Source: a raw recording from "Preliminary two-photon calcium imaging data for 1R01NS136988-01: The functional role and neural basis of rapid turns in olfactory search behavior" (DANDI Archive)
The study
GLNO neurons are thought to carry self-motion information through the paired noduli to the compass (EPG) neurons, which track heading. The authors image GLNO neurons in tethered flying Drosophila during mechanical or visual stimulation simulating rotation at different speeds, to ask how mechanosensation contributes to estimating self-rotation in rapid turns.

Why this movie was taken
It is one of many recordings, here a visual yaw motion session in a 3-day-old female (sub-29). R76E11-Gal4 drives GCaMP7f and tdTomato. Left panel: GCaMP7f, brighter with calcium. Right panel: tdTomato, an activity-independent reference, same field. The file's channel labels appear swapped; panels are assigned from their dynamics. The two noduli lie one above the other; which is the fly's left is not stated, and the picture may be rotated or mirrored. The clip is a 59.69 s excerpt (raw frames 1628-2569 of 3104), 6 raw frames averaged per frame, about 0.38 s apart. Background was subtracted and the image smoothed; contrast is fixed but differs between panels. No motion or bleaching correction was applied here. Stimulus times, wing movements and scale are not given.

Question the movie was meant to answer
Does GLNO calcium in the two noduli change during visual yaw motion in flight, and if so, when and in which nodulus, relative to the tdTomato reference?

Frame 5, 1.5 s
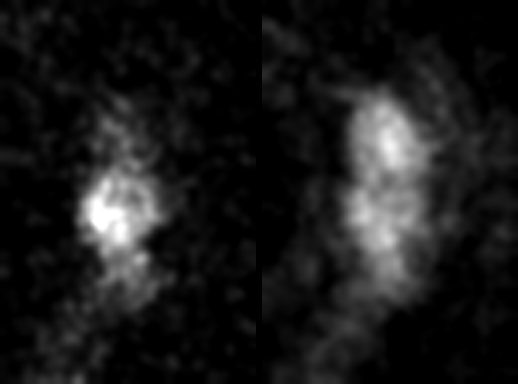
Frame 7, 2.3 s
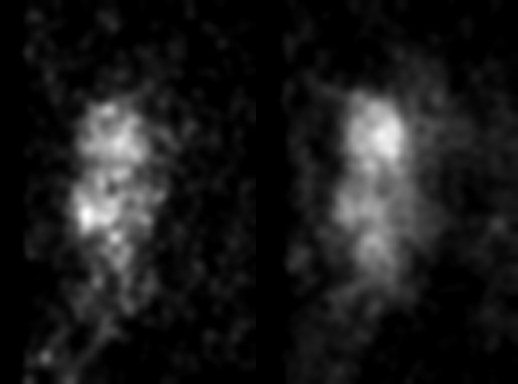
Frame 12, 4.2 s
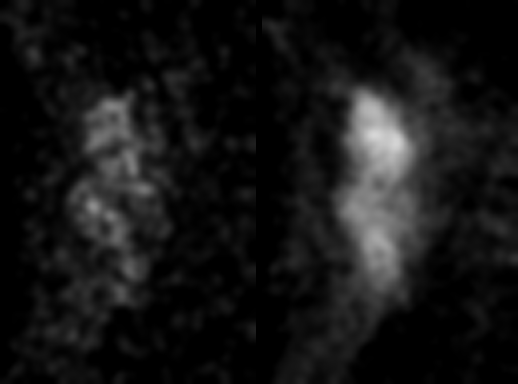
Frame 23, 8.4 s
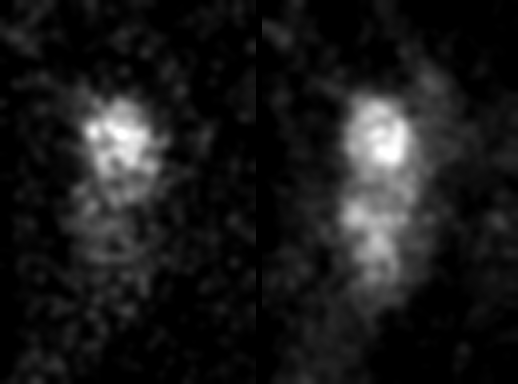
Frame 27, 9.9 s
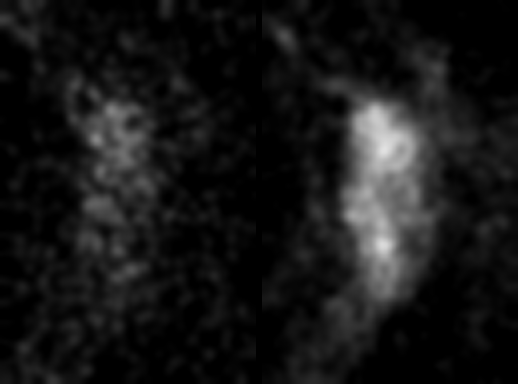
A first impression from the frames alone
The left-right balance follows a multi-bout sequence recurring every 12 to 13 s. The recurrence covers more than single switches. Strong upper-side starts fall at 17.2, 30.6, 42.9 and 55.9 s. First lower bouts start near 10.7 (moderate), 22.2, 35.6 and 48.6 s. A second lower bout follows near 14.2, 26.4, 39.8 and 52.0 s, and the lower surge at 1.5 s fits the same series one cycle earlier. A repeating order of lower, pause, lower, upper suggests a structured programme of visual motion, or steering evoked by it, rather than independent left-right flips. According to the summary, two other flies in visual yaw sessions show a weaker recurrence close to this and three in mechanosensory sessions lack it, which favours a shared visual programme. That stimulus is the driver is inference; intervals vary by about a second and only about four cycles are seen.

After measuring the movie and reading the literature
Shared 12.5-second rhythm alternates the two noduli
In 3 of 3 flies from visual-motion sessions, and 0 of 3 from mechanical ones, calcium swings between the two noduli about every 12.4 s, and the swings line up across the three flies on session time, which suggests, but without stimulus records does not prove, a common stimulus schedule.

What could not be tested comes first: no stimulus or wing record exists here, so the cause is inferred, and the full recording was not available.

GLNO neurons are thought to carry self-rotation information into the paired noduli, where it can shift the compass. The first reader saw the balance between the noduli recur every 12 to 13 s in a visual yaw session and suspected a structured visual programme.

The recurrence is real. The upper-lower GCaMP/tdTomato difference has an autocorrelation of 0.75 at 12.6 s, which shuffling its bouts never reproduced, and both halves agree. Unregistered raw GCaMP gives the same. Displacement and total tdTomato lack the period; a green background corner carries a little (R2 0.144).

The stronger test uses the dataset. All visual recordings have 3104 raw frames and each clip has a known start. If one programme drives the rhythm, phases should agree on session time. In 3 of 3 visual flies they do: 4, -9 and -8 degrees at 12.4 s (p 0.011). Aligning by clip start destroys the agreement (p 0.70), so choice of excerpt did not create it. Two flies predict the third at r 0.51 to 0.72 with almost no shift. In 0 of 3 mechanosensory flies is the component present; those share a 4.8 s clock in their switching. Each stimulus class thus seems to have its own schedule, but the classes are different flies.

Evidence against must be weighed. No pair of flies is significant alone (p 0.09 to 0.24), and allowing pictures to be mirrored raises p to 0.057. Fly 157 fails the bout-shuffle test over 8-20 s (p 0.13). A weak 3.14 s clock in visual switching, near a quarter cycle, rests mostly on 171 and 169.

The detailed claim, a repeating lower, pause, lower, upper order, is less secure. It is clean only from about 22 s, and early upper bouts at 3.4, 7.7 and 13.0 s do not fit. Beyond the slow swing, repeatability depends on the assumed period (p 0.38 or 0.04), and prediction across flies is mostly at chance.

I put 0.85 on a fixed schedule shared by these visual sessions. Whether GLNO follows the motion itself or the steering it evokes is untested. Nearest opened work is yaw tuning of noduli columnar neurons in locust (PMC10175609); P-EN noduli signals in walking flies (PMC5440168) and GLNO anatomy (PMC9477501) are also known. The addition is a slow GLNO alternation aligned on session time in three flying flies, probably mostly a readout of the protocol.

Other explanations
1. Steering evoked by the stimulus, rather than visual input itself, drives GLNO. Same timing expected; not separable here, as wing records are missing. Probability it contributes 0.5; compatible with the best explanation.
2. Free-running endogenous alternation near 12 s in each fly. For: clear rhythm, 171's own best period differs (11.8 s), pairwise phase tests are not significant, polarity-free p 0.057. Against: three-fly phase agreement on session time but not on clip time (p 0.011 versus 0.70), absence in 3 of 3 mechanosensory flies. About 0.08.
3. Irregular flips that look periodic in a short clip. For: about four cycles, 157 p 0.13. Against: surrogates in 169 and 171, halves agree. About 0.05.
4. Motion, focus, bleaching, averaging, projection or clip choice. Against: opposite changes in the two noduli, no 12.5 s component in displacement or tdTomato, unregistered and sign-only traces agree, clip-start alignment fails. For: background corner R2 0.144, possibly scattered signal or stimulus light; light alone should not act oppositely on the two noduli. Averaging 6 frames (0.38 s) is too short to create 12 s swings, though aliasing of a fast signal cannot be tested without raw frames. About 0.02.
5. A finer shared lower-pause-lower-upper programme on top of the slow swing. For: two late cycles; residual p 0.04 at 12.6 s; 171 predicted at r 0.32 with 2% of shifts as good at 12.6 s. Against: other flies and periods mostly not significant. About 0.25.

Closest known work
Nearest opened: PMC10175609 (passages). Locust recordings during gratings simulating yaw; columnar neurons innervating the noduli are tuned to turn direction, and TN neurons, named there as GLNO equivalents, are proposed to give asymmetric noduli input. Same: yaw motion and opposed noduli logic. Differs: locust, electrophysiology, columnar neurons, not GLNO imaging in flight.
PMC5440168 (passages): Drosophila P-EN calcium in left and right noduli correlates with rotational velocity in darkness while walking. Same: paired noduli imaged. Differs: downstream cell type, walking, darkness.
PMC9477501 (passages): connectome; GLNO (4 cells) give input to PEN neurons in the noduli. Anatomy only.
Not opened: PMC11703117 (locust angular-velocity model), PMC10354172 (bee motion pathways).
From memory, unverified: a preprint on visuomotor competition in the fly's rotational-velocity estimate may image GLNO; a check did not return it.
What is left as new: in three flying flies, a slow GLNO nodulus alternation aligned on session time in visual sessions only.

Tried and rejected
- Fine sequence shared across flies: harmonics 2-6 predicted from the other flies gave r -0.06 to 0.32, mostly no better than phase-shifted templates.
- A 4.2 s trial clock (small peaks): no phase agreement (coherent power 0.035 of free 0.067).
- Summed activity of both noduli as carrier of the rhythm: R2 at 12.6 s 0.01-0.08 in visual movies; the rhythm is in the balance.
- A shared period in mechanosensory D: not significant (p 0.09-0.17), though the same method finds their 4.8 s clock in switching and sum.
- Pairwise phase locking: p 0.09, 0.14, 0.24, none significant.
- Polarity-free alignment: p 0.057.
- Clip-start alignment as a trivial cause: p 0.70.
- Direct cross-correlation of overlapping session time was positive but modest at zero lag: 0.45 (169-171) and 0.26 (169-157), with higher values at other lags.
- A check was an empty run.

